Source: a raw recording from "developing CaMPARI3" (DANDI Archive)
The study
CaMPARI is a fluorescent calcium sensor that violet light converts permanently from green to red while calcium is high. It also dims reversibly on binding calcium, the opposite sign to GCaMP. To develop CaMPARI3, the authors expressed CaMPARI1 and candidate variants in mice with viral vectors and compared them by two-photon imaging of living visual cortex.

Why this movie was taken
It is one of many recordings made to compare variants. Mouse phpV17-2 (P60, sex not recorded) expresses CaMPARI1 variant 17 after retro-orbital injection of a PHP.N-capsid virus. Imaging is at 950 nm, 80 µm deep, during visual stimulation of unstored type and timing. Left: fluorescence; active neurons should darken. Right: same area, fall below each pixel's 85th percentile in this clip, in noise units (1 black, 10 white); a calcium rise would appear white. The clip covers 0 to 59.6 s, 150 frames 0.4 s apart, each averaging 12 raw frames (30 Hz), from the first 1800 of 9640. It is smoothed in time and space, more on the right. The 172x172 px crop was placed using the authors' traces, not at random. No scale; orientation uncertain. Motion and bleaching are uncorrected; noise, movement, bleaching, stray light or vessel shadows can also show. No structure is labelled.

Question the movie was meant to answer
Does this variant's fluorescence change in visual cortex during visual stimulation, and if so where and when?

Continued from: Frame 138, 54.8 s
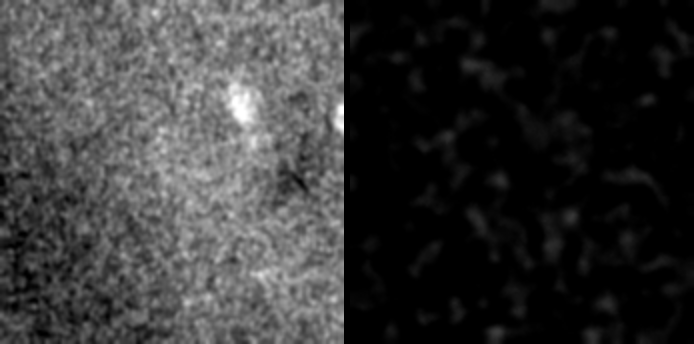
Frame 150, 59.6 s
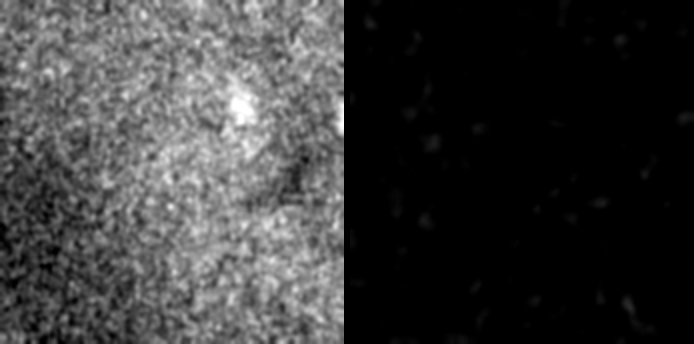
The neuropil ends the clip close to its brightest shared state, as expected if most sensor is calcium-free. The fluorescence-drop map thins through 56.4 s and is almost black by 58.0 to 58.8 s. Axons and dendrites clearing calcium could do this, but the weakly labelled region quiets too, so recovering light, blood volume or focus fits equally well. A late return to near maximum again argues against dominant bleaching. The few spots and coarser grain at 59.6 s probably reflect reduced time-smoothing at the clip's end.

The compact body narrows and dims slightly at 56.4 s, running into its tail, then is bright and broad by 58.0 s. The map stays dark over it, so slight movement suits better than calcium. The dark patch extends below it, probably a vessel or shadow.

Overall, the body's dimming from about 4.4 s, deepest at 8.8 s and recovered by 10.8 s, remains the best local candidate, though its tail brightened as it dimmed. The neuropil's shared dips recur about every eight seconds, as a repeated stimulus could drive, but their cause is not shown. None of this says that variant 17 cannot sense calcium.

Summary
Sensor-filled axons and dendrites make up most of this superficial visual cortex. When channels admit calcium, calmodulin in CaMPARI binds its peptide and dims the green form; pumps and buffers then restore brightness.

The neuropil dims and recovers together by 1 to 4%, with main troughs near 6, 13, 22, 29, 37.6, 45.6 and 54 s, about eight seconds apart, and extra dips near 25 and 41 s. Most dips spare the weakly labelled region; the largest, at 54 s, does not. The compact bright body, perhaps a small soma or thick dendrite, dimmed from about 4.4 s, lost about 60% of its contrast by 8.8 s and recovered by 10.8 s. Its tail brightened as it dimmed and faded as it recovered, which favours movement through focus.

The field also brightens by about 5% over the minute, and the weakly labelled region gains almost as much as the rest. The drop map therefore starts raised everywhere and under-reports late dips. Light or focus drift fits this better than falling resting calcium.

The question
The movie answers the question partly. Fluorescence does change, and the shared dips look externally timed: an eight-second cycle explains over a third of the neuropil's variation once the slow trend is removed. Four of five other recordings, three of variant 17 and one of variant 12, show the same cycle, dimmest 6 to 7 s into each cycle counted from the recording's start, although their clips begin up to four minutes apart. Free-running vessel oscillations or arousal would not keep that timing, so a repeated visual stimulus is probable; its timing is not stored, so this is inference, and an instrument cycle is not excluded.

Visual timing would not make the dips calcium. In mouse visual cortex, gratings also dim calcium-insensitive GFP under two-photon imaging, attributed to blood absorbing light (PMC12119086). Some dips here recover faster than CaMPARI1's calcium release in solution, about 3.4 s (PMC6202339), though this variant may be quicker. The best local candidate is the compact body at 4.4 to 10.8 s; one deep event cannot be tied to the stimulus. In other recordings, somata with variant 17 lose roughly 40 to 65% of their contrast and recover, so nothing here suggests that the variant fails.

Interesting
1. The neuropil dips keep an eight-second beat shared between recordings. I am fairly sure of the timing, unsure whether calcium or blood drives them. Averaging the full 9,640 frames by cycle, with vessel diameter measured and a calcium-insensitive mutant imaged beside it, would separate these. One recording, of variant 14, shows no clear cycle.

2. The compact body's dimming and its tail's brightening mirror each other from 6 to 11 s. Confidence is moderate that both are real structures near the focal plane, low that the dimming is calcium. A depth stack would show whether they join, and a second, calcium-insensitive label would show whether the body moved or dimmed.

3. The body's weaker lows, near 23.6, 31.6 and 41 s, come about half a second to two and a half seconds after shared dips. A slowly releasing sensor, or tissue shifting as vessels dilate, could cause that lag. Confidence is low; tracking movement in the full record would test it.

